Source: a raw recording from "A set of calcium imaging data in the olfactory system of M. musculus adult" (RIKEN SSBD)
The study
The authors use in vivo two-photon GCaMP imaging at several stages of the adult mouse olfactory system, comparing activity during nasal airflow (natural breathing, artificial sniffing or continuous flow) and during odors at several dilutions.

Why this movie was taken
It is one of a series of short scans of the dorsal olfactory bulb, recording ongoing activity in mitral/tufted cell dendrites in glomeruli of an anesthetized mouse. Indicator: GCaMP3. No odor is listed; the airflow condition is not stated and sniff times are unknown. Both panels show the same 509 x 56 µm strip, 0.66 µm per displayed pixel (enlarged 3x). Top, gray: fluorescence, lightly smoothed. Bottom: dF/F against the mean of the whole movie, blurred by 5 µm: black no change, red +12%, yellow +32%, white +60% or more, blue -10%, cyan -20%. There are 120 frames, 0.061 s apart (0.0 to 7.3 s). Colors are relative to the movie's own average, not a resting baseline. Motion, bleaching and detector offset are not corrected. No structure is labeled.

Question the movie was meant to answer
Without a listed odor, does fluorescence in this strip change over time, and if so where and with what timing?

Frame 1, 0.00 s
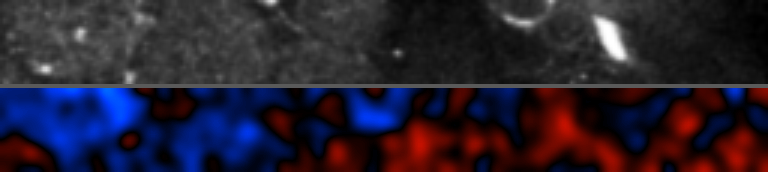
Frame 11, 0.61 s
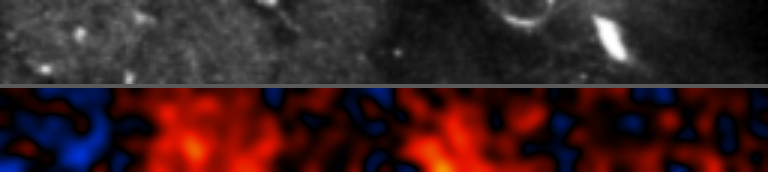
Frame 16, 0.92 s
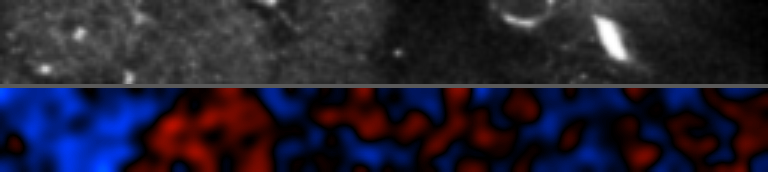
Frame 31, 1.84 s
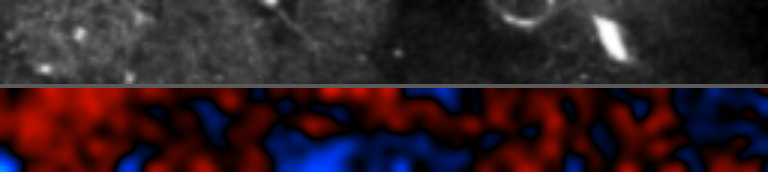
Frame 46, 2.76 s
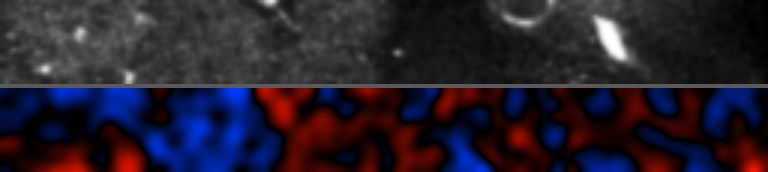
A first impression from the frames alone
Two glomerulus-sized patches beat at 2.9 Hz in near antiphase across an intervening patch that barely beats. Frames: the first patch is low while the fourth is raised at 2.70, 5.09, 6.13 and 6.50 s. The relation is reversed at 3.50-3.56 and 3.93 s. The notes count 21 first-patch peaks with none skipped. Known: mitral/tufted activity can lock to breathing without added odor, and preferred phase varies. Inference: the antiphase pair are not neighbours and the second patch between them hardly shares the beat, so simple nearest-neighbour inhibition is a poor explanation. Better candidates are separate sensory phase tuning, longer-range short-axon cell inhibition, or tufted-like versus mitral-like phase preference in the labelled dendrites. Rows at the same height are sampled almost together if the fast scan axis runs along the strip, so line-scan delay should not create this offset. Breathing was not recorded, so absolute phase is unknown.

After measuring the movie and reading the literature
Two nearby glomeruli pulse in near-opposite rhythm
In one 7-second scan of an anesthetized mouse's olfactory bulb with no listed odor, two glomerulus-sized patches brightened about 2.9 times a second at nearly opposite moments while the patch between them showed no detectable beat; this did not recur in two other strips, and breathing, the likely pacemaker, was not recorded.

What is missing comes first. No breathing or airflow trace, second color, cell label or repeat scan of this field exists, so neither the pacemaker nor the cause of the phase gap can be tested. The opposed pair was found in 1 of 3 usable strips.

Within that strip it is solid. The leftmost patch brightens 21 times in 7.3 s, at 2.90 Hz, skipping none. The lower half of the patch right of the fine neurite carries the same rhythm at 160±6°, about 155° when equal rows are compared. It is in the opposite half-cycle in 21 of 21 cycles, though in only 91 of 120 frames. A region chosen in one half of the movie gives the same phase in the other, and no surrogate of 1000 made so large a locked cluster. The patch between has no significant beat; its limit is about 2.6%, since an added 3% beat was always found. The reader's named frames reproduce.

Could the processing have made it? The measurement uses the gray panel, and the color panel, with its subtraction of the movie mean, agrees. A mean over time cannot create opposite rhythms in two places, and the quiet patch between argues against a shared subtraction. Scan delay is visible, about 43° from top to bottom, but equal rows were compared. In-plane motion is under 0.05 µm. Axial motion remains unproven either way; static edges carry about 1%.

Some results cut against a simple story. The darker patch locks at 93°, so there are at least three phases. An opposed sliver touches the first patch, weakening the argument that opposed regions are not neighbours. The upper half of the opposed patch does not lock. The opposed beat lacks a clear fast-rise, slow-fall shape. A weak negative residual at 0.12 s (r=-0.19, p=0.09) is in the direction inhibition predicts; beat size shows no link (r=-0.01 and -0.24), but 21 cycles could miss a moderate one.

Other strips beat at 2.74 and 2.77 Hz. One has patches from -48° to 86°, the other only 2-33°; neither has an opposed pair.

The best account is breathing- or airflow-locked activity with patch-specific phase. This is known: mitral and tufted cells prefer different sniff phases without odor (PMC7378796), and clean air alone drives locked signals (PMC3610170). The probable source, Iwata et al. 2017, could not be opened. What is left is one clear example of a known kind.

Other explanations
1. Inhibition linked to the first patch: about 13%. For: after removing the mean cycle, the opposed region tends to be lower 0.12 s after a larger first-patch signal (r=-0.19, -0.16, -0.15 at lags of 2-4 frames), but not significantly (p=0.09), and the quiet right-hand control gives -0.15. Against: cycle amplitude does not predict the depth of the opposed beat (r=-0.01; -0.24, p=0.30, by peak-to-peak; next cycle +0.16, p=0.51), and the zero-lag residual is +0.19. With 21 cycles only r of about 0.58 or more would be reliably found, so inhibition is not excluded. The reader's 'not neighbours' argument is weakened by the small opposed sliver touching the first patch.
2. Tufted-like versus mitral-like phase preference as main cause: about 11%; overlaps the best explanation. For: the two types prefer different phases in imaging. No depth or cell-type cue here to test it.
3. Axial motion or tissue tilt: about 4%. Against: in-plane locked shift under 0.05 µm, sharpness of the right-hand static structures locked by only 0.3%, several phases with sharp borders. Untested without a red marker; the 0.8-1.4% at static edges is likely small residual motion.
4. Detector undershoot or scan timing: about 1%. The patch between and the upper half of the same patch should show it and do not; row delay is about 43° from top to bottom and matched rows were compared.
5. Chance alignment: under 1% (map-wide 0 of 1000 surrogates as large).

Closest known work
PMC7378796 (opened), the nearest opened: same - two-photon calcium imaging without odor, mitral and tufted cells and glomerular input locked to sniffing, with different preferred phases. Differs - GCaMP6f, cell bodies and sensory axons, recorded breathing. Left as new here: only one side-by-side example, in mitral/tufted dendrites, of a near-opposite pair across a patch with no detectable beat.
PMC6597857 (opened, passages): same - mitral/tufted imaging tied to inhalation, including phasic suppression by clean air. Differs - artificial inhalation, mostly odor, single cells.
PMC3610170 (opened, passages): same - respiration-locked mitral/tufted GCaMP signal, also in clean air. Differs - mostly whole-bulb average.
PMC5179112 (opened, passages): same - respiration-locked mitral/tufted firing without odor, cell-specific phase tuning. Differs - electrical recording.
PMC13116878 (opened, passages): same - airflow-driven, glomerulus-specific ongoing activity. Differs - slow basal levels, awake mice.
Iwata et al. 2017: probable source, not available, not opened.

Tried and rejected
Whole-patch averaging diluted the effect; its lower half carries it. My first choice of that half came from the lock-in map, so it was repeated with split-half selection and a map-wide surrogate. Tests for inhibition were not significant. Motion by registration, injected shifts and sharpness was too small. Two runs stopped on a plotting and a file error and were rerun.

